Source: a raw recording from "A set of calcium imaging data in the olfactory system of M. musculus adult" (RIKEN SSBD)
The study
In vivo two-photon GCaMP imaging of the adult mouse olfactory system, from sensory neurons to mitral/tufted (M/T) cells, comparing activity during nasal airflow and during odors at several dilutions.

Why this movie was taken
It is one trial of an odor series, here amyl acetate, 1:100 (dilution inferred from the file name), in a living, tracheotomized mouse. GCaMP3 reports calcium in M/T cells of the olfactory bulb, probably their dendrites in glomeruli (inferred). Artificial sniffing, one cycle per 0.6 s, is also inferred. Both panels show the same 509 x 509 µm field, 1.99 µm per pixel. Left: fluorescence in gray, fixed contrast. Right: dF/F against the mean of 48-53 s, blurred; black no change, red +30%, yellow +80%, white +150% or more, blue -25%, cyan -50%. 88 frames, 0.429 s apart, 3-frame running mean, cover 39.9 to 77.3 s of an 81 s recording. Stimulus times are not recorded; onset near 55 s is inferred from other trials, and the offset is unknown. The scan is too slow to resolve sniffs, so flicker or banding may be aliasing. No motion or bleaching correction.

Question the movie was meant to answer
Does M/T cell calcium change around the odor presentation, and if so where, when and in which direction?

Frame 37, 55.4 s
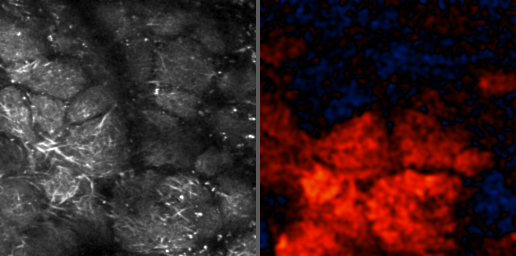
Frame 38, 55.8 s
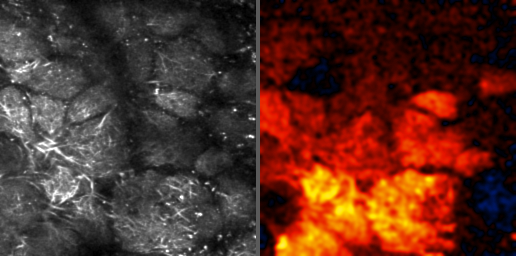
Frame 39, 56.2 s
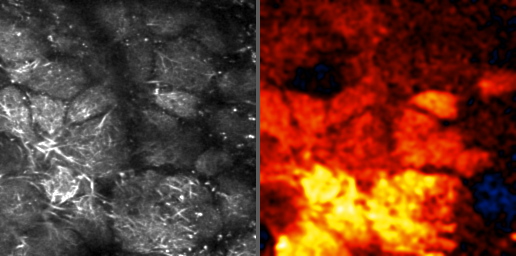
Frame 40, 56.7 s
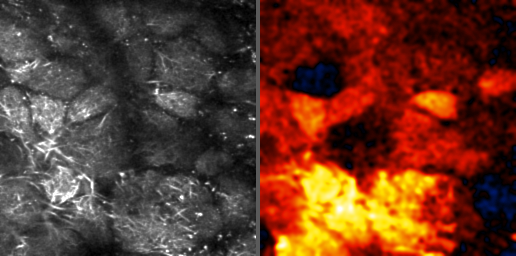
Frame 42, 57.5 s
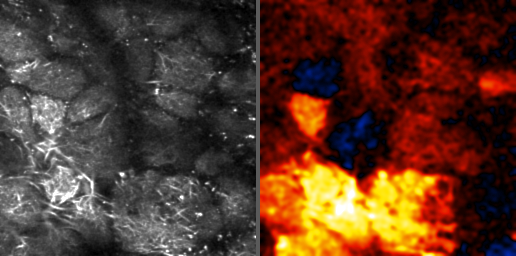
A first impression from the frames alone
A glomerulus falls silent after onset, is recruited again late in the odor, then gives the largest off-response. Frames: it takes part in the broad rise at 55.4-56.2 s and is near reference by about 58 s. From about 61.4 s it is weakly and fluctuatingly active, reaching about +20%. It jumps to about +60% at 68.3 s and needs more than 8 s to decay to about +9%. Inference: the second recruitment grows while the main responders weaken, so it could be gradual release from lateral inhibition, with the switch completing that release. Late-arriving input or aliased sniffs could also explain it.

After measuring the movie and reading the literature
Glomerulus fades, creeps back, flares at odor end
In one mouse's smell center, one small relay unit dips after the start of a long odor, slowly creeps back while the odor seems to continue, and flares when the odor appears to stop, in all three recordings of the same field, but the cause was not tested.

First, what could not be tested: there is no blank, no sensory-terminal movie, no other dilution, no silencing and no valve record here. The cause is therefore open, and what follows concerns one glomerulus in one field over three trials.

Seen: this small dim glomerulus right of center dips after onset, ramps up over about 8 s and peaks when the strong responders collapse near 67 s, in 3 of 3 trials. In trial 9 gray dF/F runs +45% at onset, +4%, +24%, +99% and +17% at the end. With a region drawn without trial 9, the ramp is 11, 17 and 26% and the off step 60, 66 and 62% in trials 7, 8 and 9. Of 400 discs over the field, the five that combine ramp and off step in every trial all lie in this glomerulus. Drift, saturation, bleed-through, the running mean and the excerpt do not account for the ramp.

Several measurements go against the first reader. The onset response is not distinct from the surround in trial 7. The dip goes below reference in trials 7 and 8, so the ramp there is at first recovery from suppression; activity above reference before the switch is clear in trial 9, modest in trial 8 and absent in trial 7. The off step is not the largest, since an oval neighbor steps more in all three trials, and the slow decay is matched by another glomerulus.

Untested: mechanism. The reader proposed release from lateral inhibition. The ramp mirrors the strong responders' decline within trials, and one strong responder remains anticorrelated after detrending, but another is positively correlated, and the ramp grows across trials while their decline does not. The near-constant off step speaks mildly against one release completed at the switch; it is weak evidence, because constant steps are usual in this field. Since 45 of 57 discs with off steps also rise at onset, a valve transient is a serious rival for the switch responses, though not for the ramp.

I lean, below even odds, to a glomerulus whose net drive is cut while odor is strong and recovers with adaptation. Slowly growing glutamate drive in weakly responsive glomeruli at high concentration is published; the link to non-monotonic glomeruli is mine, and its authors say theirs is not rapid adaptation.

The nearest paper, PMC8474650, counted 28 of 500 mitral/tufted measurements with on and off responses. What is left as new is the ramp joined to an off-peak, varying between trials. The record has no paper text, so the source could not be checked.

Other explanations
1. Release from lateral inhibition by strong responders, completed at the switch (the reader's view). About 0.25. Silencing not testable here.
For: within trials the ramp anticorrelates with their decline (r -0.70 to -0.88 for 'big' and 'mid'); the off rise starts as they fall; detrended correlation with 'big' is negative in 3 of 3 trials (-0.60, -0.26, -0.21).
Against: any monotone trends correlate; detrended correlation with 'mid' is positive in 3 of 3 (+0.35 to +0.50). Across trials the ramp grows 1.6-2.5 fold by any ROI or subtraction while 'mid' declines at 4.1-4.4%/s throughout and 'left' declines less (4.0, 1.8, 1.1%/s). The off step is near constant however far recovery had gone. But that test is weak: a near-constant step is usual in this field (median coefficient of variation 0.10 over 57 discs with off steps). PMC8059884 reports suppressive M/T calcium nearly always accompanied by glutamate suppression.

2. Pressure or flow transient at the valve, read by mechanosensitive receptor neurons. About 0.2, raised from my first draft.
For: 57 of 400 discs step up at the switch in 3 of 3 trials, and 45 of those 57 also rise at onset, so this glomerulus shares a regional, stereotyped pattern.
Against: it does not explain the ramp. A blank trial would decide.

3. Late input or residual odor. About 0.07. Compatible with the slow decay; does not explain the dip below reference.

4. Artefact. About 0.03; see tried_and_rejected.

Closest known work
Nearest: PMC8474650 (opened). Two-photon M/T glomeruli: 28 of 500 measurements had both on and off responses, 2 off responses, 9 suppression; such dynamics were not seen in input measurements and were attributed to bulb processing. Same: on-off sequence in M/T glomeruli. Differs: repeated pulses; the passages read do not describe a ramp between dip and off-peak.

PMC8059884 (opened, passages): glutamate onto M/T dendrites; higher concentration gives more adaptation in strong glomeruli and slowly increasing responses in weak ones; calcium follows. Same: rising weak glomerulus beside adapting strong ones. Differs: 2-4 s odors; no off-peak in the passages read.

PMC11908152 (opened, passages): M/T glomeruli whose response rises then falls with concentration. Differs: amplitude, not time within a trial.

PMC3578271 (opened, passages): off responses locked to odor end, one example with isoamyl acetate. Differs: juxtaglomerular neurons.

PMC6397952 (opened, passages): M/T cells responding to concentration decrements. Differs: spikes, sniff timescale.

PMC3610170 (opened, passages): apparent offset responses from sniff bursts in awake mice; less relevant to tracheotomized mice.

Left as new: only the combination of ramp and off-peak in one glomerulus, with a ramp that differs between trials.

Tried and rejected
Could projection, averaging or excerpting produce it?
- 3-frame running mean: smears edges by about one frame and damps sniff flicker; it cannot make an 8 s ramp. It does blur the order of events at the switch, so onset order is not claimed.
- Excerpt (39.9-77.3 s of 81 s): the reference is 48-53 s; pre-odor ramp control is 0 to +1.2%.
- Gamma, black level and dim tissue: inflate gray dF/F about twofold over color; sign and repeat unaffected. Trial 9's reference is about 9% lower than trial 7's (21.7 against 24.0), which inflates its percentages; in gray units the ramp still is 2.5, 3.6, 5.2.
- Bleed-through: ring-subtracted ramp 2.8, 3.3, 4.5 gray units.
- Circular ROI: result holds with trials 7-8 ROI and ellipse.
- Drift and saturation: checks. Axial movement cannot be excluded directly.
- Withdrawn after checking: 'long decay is distinctive' and 'ramp more than doubles' (1.6 fold when ring-subtracted).
- Frame-to-frame coupling: conflicting signs and possible sniff aliasing; not used.
- Trial order is inferred from file numbers, so sensitization is not claimed.

